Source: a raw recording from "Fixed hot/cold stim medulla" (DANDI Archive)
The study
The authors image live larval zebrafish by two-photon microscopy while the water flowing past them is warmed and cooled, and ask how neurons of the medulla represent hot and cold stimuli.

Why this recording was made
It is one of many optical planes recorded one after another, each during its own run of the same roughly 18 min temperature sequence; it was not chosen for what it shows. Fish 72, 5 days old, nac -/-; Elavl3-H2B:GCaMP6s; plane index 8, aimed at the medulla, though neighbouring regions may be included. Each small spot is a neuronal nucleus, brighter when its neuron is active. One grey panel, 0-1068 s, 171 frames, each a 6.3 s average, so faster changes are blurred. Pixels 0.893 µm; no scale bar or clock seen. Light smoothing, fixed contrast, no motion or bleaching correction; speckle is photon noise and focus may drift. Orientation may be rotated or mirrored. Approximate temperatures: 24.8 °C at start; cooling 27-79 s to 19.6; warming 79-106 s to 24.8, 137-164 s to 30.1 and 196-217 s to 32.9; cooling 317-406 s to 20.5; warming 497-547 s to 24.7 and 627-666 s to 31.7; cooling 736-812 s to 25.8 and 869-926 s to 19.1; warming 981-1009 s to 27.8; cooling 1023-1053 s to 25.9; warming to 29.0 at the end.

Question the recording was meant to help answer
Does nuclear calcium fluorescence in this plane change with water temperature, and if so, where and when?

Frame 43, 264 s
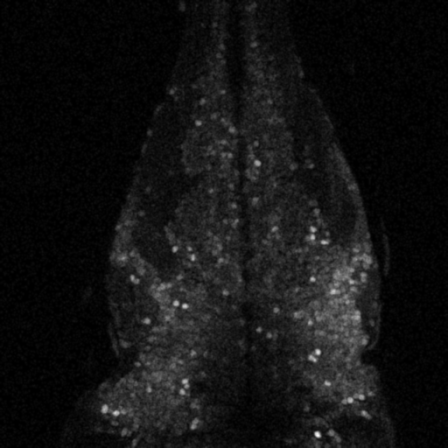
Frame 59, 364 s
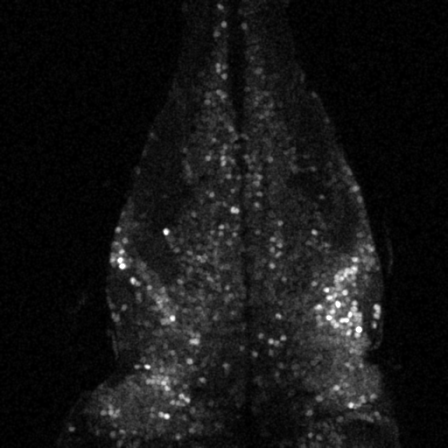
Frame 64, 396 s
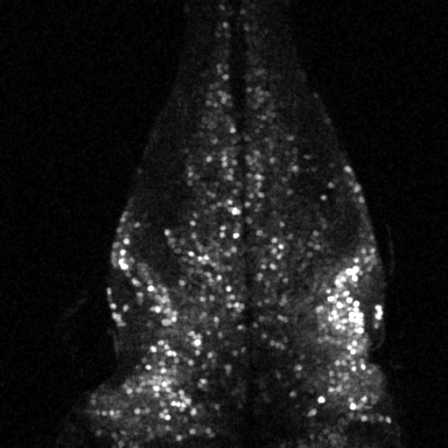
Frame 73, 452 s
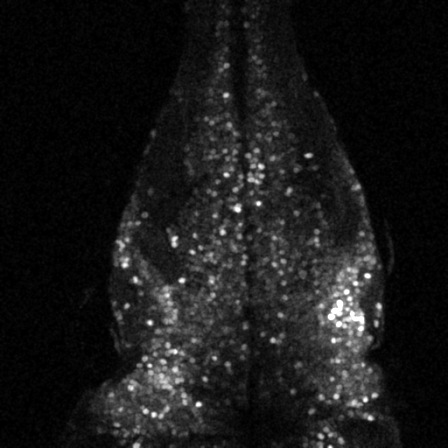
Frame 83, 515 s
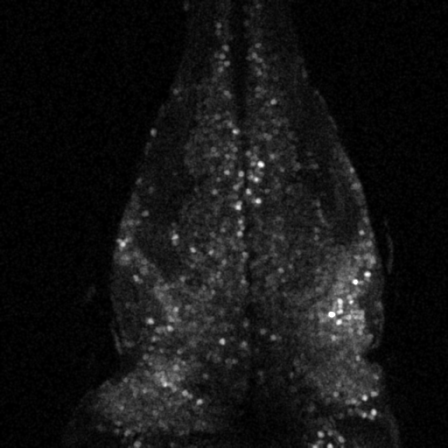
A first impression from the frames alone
The same small rostral groups light up in both hot plateaus: candidate delayed, sustained-warmth neurons. Seen: on the strong-cluster side, a compact pair is bright at 239-333 s (about 33 °C plateau). A pair at nearly the same place is bright again at 697-792 s (about 31.7 °C plateau and early cooling). Opposite groups stand out at 239, 270 and 760 s. They are absent or dim in the 214 s burst, stay on while the neuropil-bordering strings fade, and are gone by 364 s and 823 s, at about 26 °C both times. Inference: they could signal sustained heat with a slow onset and a similar switch-off temperature, which adapting and burst neurons do not provide. Caveat: the plane follows temperature history, and the opposite group is missing at 264 s but present at 270 s, so the same hot plane could simply reveal constantly bright nuclei.

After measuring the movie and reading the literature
Hindbrain neurons that track heat with long delay
In two larval zebrafish, a few dozen hindbrain cells brightened in both periods of strong heat, and most of those that could be fitted lagged the water temperature by tens of seconds, whereas nearly all cold-responsive cells in the same recordings followed it promptly.

The control this claim most needs, a calcium-independent marker or neighbouring depths imaged at once, does not exist here, and one measurement counts against a delayed onset: at the second heating in both fish, the cells brighten as the optical section itself returns to its plateau position.

With that said, the observation holds. Two neighbouring nuclei on the strong-cluster side and one at a similar level across the midline are bright in both hot plateaus and near zero at 25 °C, in the cold and during mild warming to 29-30 °C. The sides correlate at 0.94-0.95. Two of the three were already rising at 214-219 s, so 'absent in the burst' is too strong. Frames are 6.3 s averages, which could blur but not create lags of tens of seconds; uncorrected drift and focus could alter brightness, and were the main thing tested.

Could focus create the pattern? Probably not the pattern itself. In frames outside the plateaus where the surroundings match the plateau section, 11 of 12 nuclei (3 in fish 72, 9 in fish 89) sit at 9% of plateau level or less, one at 32%. Fits restricted to matched frames still prefer a lag of 30 s or more in 12 of 12 nuclei. During the second switch-off the surroundings barely change while the pair loses four fifths of its signal. The mild-warming silence in fish 72 is weaker evidence, because that section matches poorly (0.57-0.69).

Is the lag general? My first scan favoured slow cells by design, so I repeated selection without any condition on ramps. Of 44 well-fitted hot nuclei, 31 lag by 40 s or more and 8 by 10 s or less; of 357 cold nuclei, 1 and 342. Prompt cold cells argue against slow tissue temperature or a slow indicator. These numbers come from two fish with two plateaus each, and plane 10 gives only 2 of 6. The exact lag is uncertain, 30-150 s under the strictest matching. In the original scan, three of the five other movies were no better than control pairings.

The reader's similar switch-off temperature is not supported as a rule: in fish 89, 8 of 9 nuclei switched off at lower temperature after faster cooling, as a lag predicts.

Seen: repeated, sustained, late-ending brightness in heat. Inferred: a thresholded running average of temperature. Untested: whether the cells sense heat or follow behaviour, what mechanism delays them, and what they are. The nearest paper opened (PMC12151342) does not report such cells in the passages read; earlier zebrafish work recalled but not readable may describe slow heat cells.

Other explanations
1. Focus that depends on temperature history reveals constantly bright nuclei (about 12%). For: drift is thermally locked; surroundings alone, from frames over 94 s away, predict the cells' trace (R2 0.89-0.90); both second onsets coincide with the section returning. Against: the same predictor works for cold cells (0.92-0.94), so it is not specific; matched-section fits and off-levels; repeat in fish 89.
2. Real activity, with focus shaping much of the apparent onset delay (about 35%). For: as above, and the third nucleus fills in at 257 s as the section arrives. Against: offset lags at near-constant section and matched-section fits.
3. Deep-tissue temperature lag or slow indicator (about 5-10%). Against: 342 of 357 cold nuclei follow within 10 s; 27 heat-burst nuclei peak during the ramp. Their quick fall (79 to 32 in one frame) is weak evidence, since they were selected to be dark later.
4. A fixed switch-off near 26 °C, as the reader proposed (about 15%). Fits the 3 nuclei of fish 72. In fish 89, 8 of 9 nuclei used for fits fell to half at 22.4-25.3 °C after fast cooling and 8 of 9 at 25.4-25.5 °C after slow cooling (exceptions 27.3, 26.9), as a lag predicts.
5. Heat-driven movement or arousal rather than sensing (about 25% as the cause of the activity): no behaviour recorded, untestable.

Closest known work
Opened: PMC12151342 (Anderson et al. 2025; passages read). Same: larval zebrafish, temperature and neurons. Differs: tests sensorimotor feedback at 25-28 °C; the passages read report no delayed, sustained heat cells in the medulla. Left as new relative to it: slow heat beside prompt cold responses in single hindbrain nuclei.
Abstract only: PMC10171858 (eLife 2023): persistence of spontaneous turning-circuit activity depends on water temperature; not a heat-plateau response.
From memory, not readable here (the guessed id PMC6078808 is not in the collection): Haesemeyer et al. 2018 described slow and fast heat-responsive hindbrain types. If so, slow heat cells are a known kind and only the long lag and the contrast with cold would be new. Untested.

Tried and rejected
Original scan as proof of lag: rejected, because it required silence at mild warming and during the second ramp; replaced by the unconstrained selection. Nearest-neighbour prediction from texture as a focus test: not specific. Mirror test (nuclei missing only at the plateaus: 0 and 1): weak, as only 11-12 nuclei are bright in all epochs. Single gauge nucleus dimming near 360 and 800 s: suggestive of a brief focus shift, counts mildly against the off-timing. Signing the drift against plane 10: between-plane match at chance, 0.22 vs 0.20. Noisy fish 89 scan hits (7 of 16) were left out of the fits by eye.

